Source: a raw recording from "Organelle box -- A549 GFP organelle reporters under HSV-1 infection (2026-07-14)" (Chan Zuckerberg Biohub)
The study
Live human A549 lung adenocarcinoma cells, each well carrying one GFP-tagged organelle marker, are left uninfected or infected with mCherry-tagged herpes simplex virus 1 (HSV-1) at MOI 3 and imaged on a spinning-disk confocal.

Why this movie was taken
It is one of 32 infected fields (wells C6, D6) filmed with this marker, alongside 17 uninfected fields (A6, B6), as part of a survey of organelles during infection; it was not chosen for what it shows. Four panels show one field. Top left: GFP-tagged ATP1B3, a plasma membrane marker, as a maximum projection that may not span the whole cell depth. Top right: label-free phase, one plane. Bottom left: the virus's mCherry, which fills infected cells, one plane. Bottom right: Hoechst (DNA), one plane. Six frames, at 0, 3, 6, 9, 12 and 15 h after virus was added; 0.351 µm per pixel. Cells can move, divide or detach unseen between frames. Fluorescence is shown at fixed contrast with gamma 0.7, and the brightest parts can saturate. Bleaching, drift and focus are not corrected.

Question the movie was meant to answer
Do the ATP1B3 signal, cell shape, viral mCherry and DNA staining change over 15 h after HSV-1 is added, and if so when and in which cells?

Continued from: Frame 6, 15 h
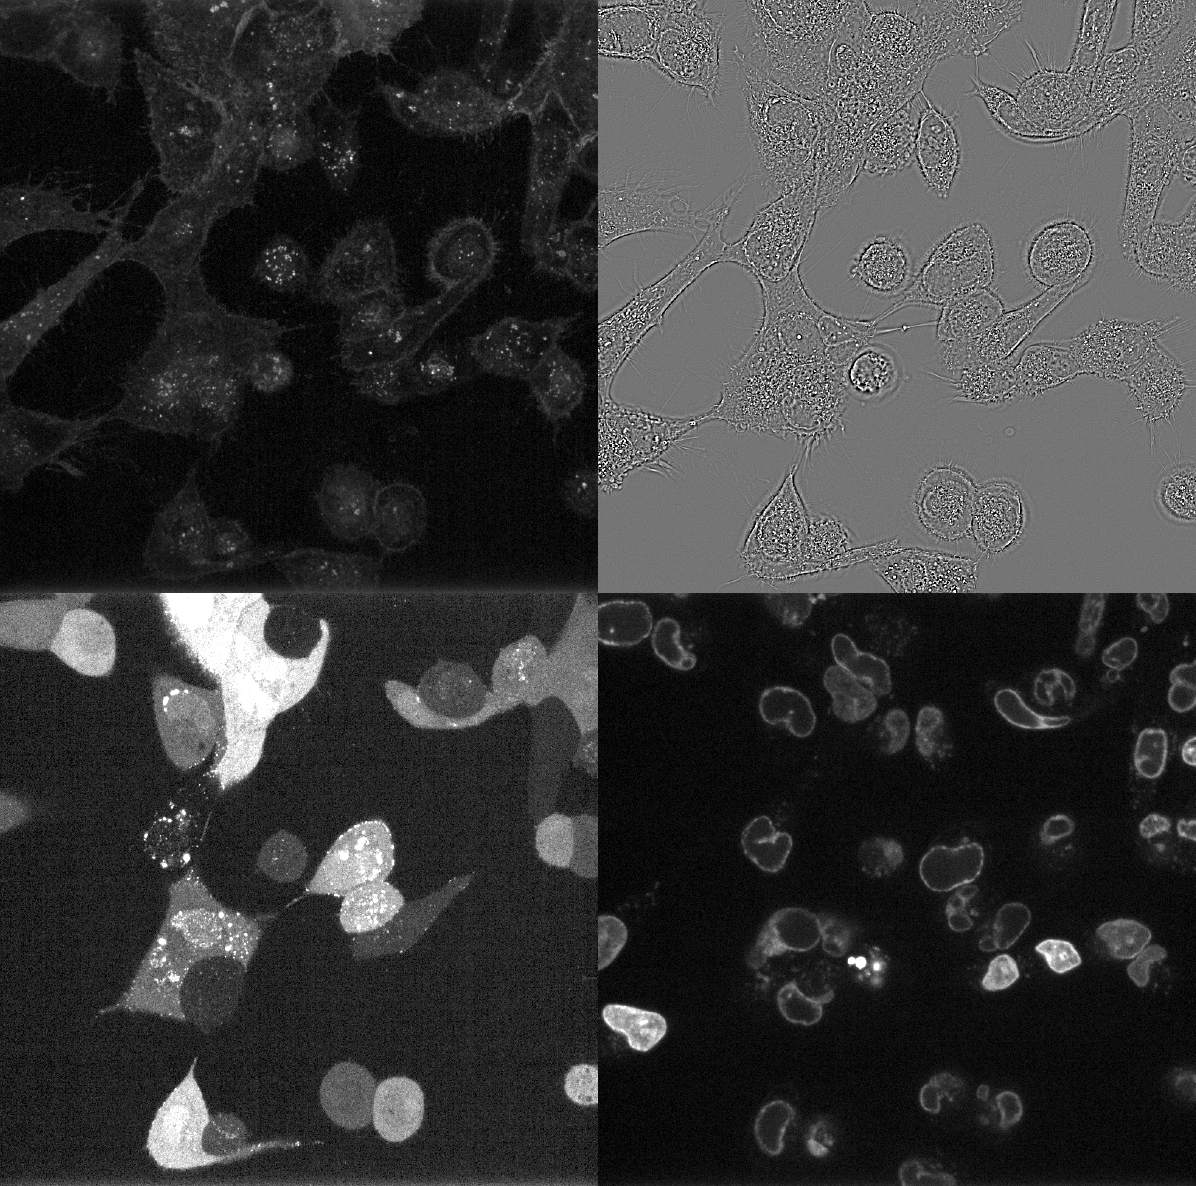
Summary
These A549 cells began as an epithelial-like sheet, joined along ATP1B3-marked contacts, and HSV-1 infection progressed as it came apart. By 3 h gaps and retraction fibres had opened between many cells, while no viral mCherry was detectable. At 6 h faint mCherry marked the first cells expressing viral genes, and DNA-poor areas appeared in about a quarter of nuclei. By 9 h some cells were bright, and many nuclei had become hollow with DNA at the rim. This fits replication compartments expanding and pushing host chromatin aside, as known for HSV-1 (PMC6832731), though nothing here labels viral DNA. From 12 to 15 h late starters turned on and most cells became positive, to very different levels. Cells meanwhile rounded or stretched into strands, and one rounded cell probably became a crescent around a neighbour. ATP1B3 signal per covered area fell to about a third but stayed at rims and puncta, so the pump subunit was reduced, not cleared. One cell died, probably by apoptosis, before the reporter appeared; fragmented DNA, probably the same corpse, persisted without clear mCherry.

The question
All four features change. Cell shape changes first, by 3 h in places and across the sheet by 6 h; cover falls from over 80% to about 40% by 12 h. mCherry appears in a few cells at 6 h, is strong in a subset at 9 h and reaches about 70% of nuclei by 15 h. Chromatin clearing starts around 6 h and involves over half of nuclei by 12 h, including some in cells without clear mCherry. ATP1B3 contact lines fade from 3 h and are mostly gone by 6 h. Its signal per covered area is down 18% at 3 h, a third at 6 h, half at 9 h and about 65% at 15 h.

Three uninfected fields spread to nearly full cover, keep dividing, rarely show cleared nuclei and lose only 15–30% of ATP1B3 signal by 15 h. Two other infected fields retract, clear their chromatin and dim much as this one does. Sustained retraction, chromatin clearing and most of the dimming therefore go with infection; bleaching is a minor part. The 3 h changes are less secure: fading contact lines and some dimming also occur in uninfected fields, and the two other infected fields had not lost cover by then. Dimming occurs in mCherry-positive and mCherry-negative areas alike, so early host shutoff before the reporter, altered trafficking and fewer overlapping membranes all remain possible. The 3 h gaps limit timing and tracking.

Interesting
1. Three cells with bright, DNA-filled nuclei remain mCherry-negative through 15 h. Two are probably the clumpy pair from 0 h; the third is probably another bright 0 h nucleus. In other HSV-1 infections, cells later in the cycle, with high geminin, were less likely to start viral expression (PMC5676043), so cell-cycle state could delay these. A trait that also raises Hoechst uptake, or chance, is possible. I am moderately sure of the pattern and unsure of lineage. Frequent imaging with a cell-cycle reporter and ICP4 staining would test it.

2. Several nuclei hollow out without clear mCherry, and one such cell has only puncta. Reporter expression may lag, or mCherry may be lost or degraded. The hollowing is clear and rare in uninfected fields, so its viral cause is probable. ICP8 staining with viral-DNA FISH would settle it.

3. Beside the packed cluster, fine mCherry puncta at 9 h give way to fewer, larger ones along the nuclear rim by 12–15 h, and the cluster's own puncta coarsen by 12 h. They could be coalescing aggregates or mCherry in lysosomes. The change is clear, its mechanism unknown. Z-stacks with lamin and LAMP1, plus fast imaging for fusion, would discriminate.

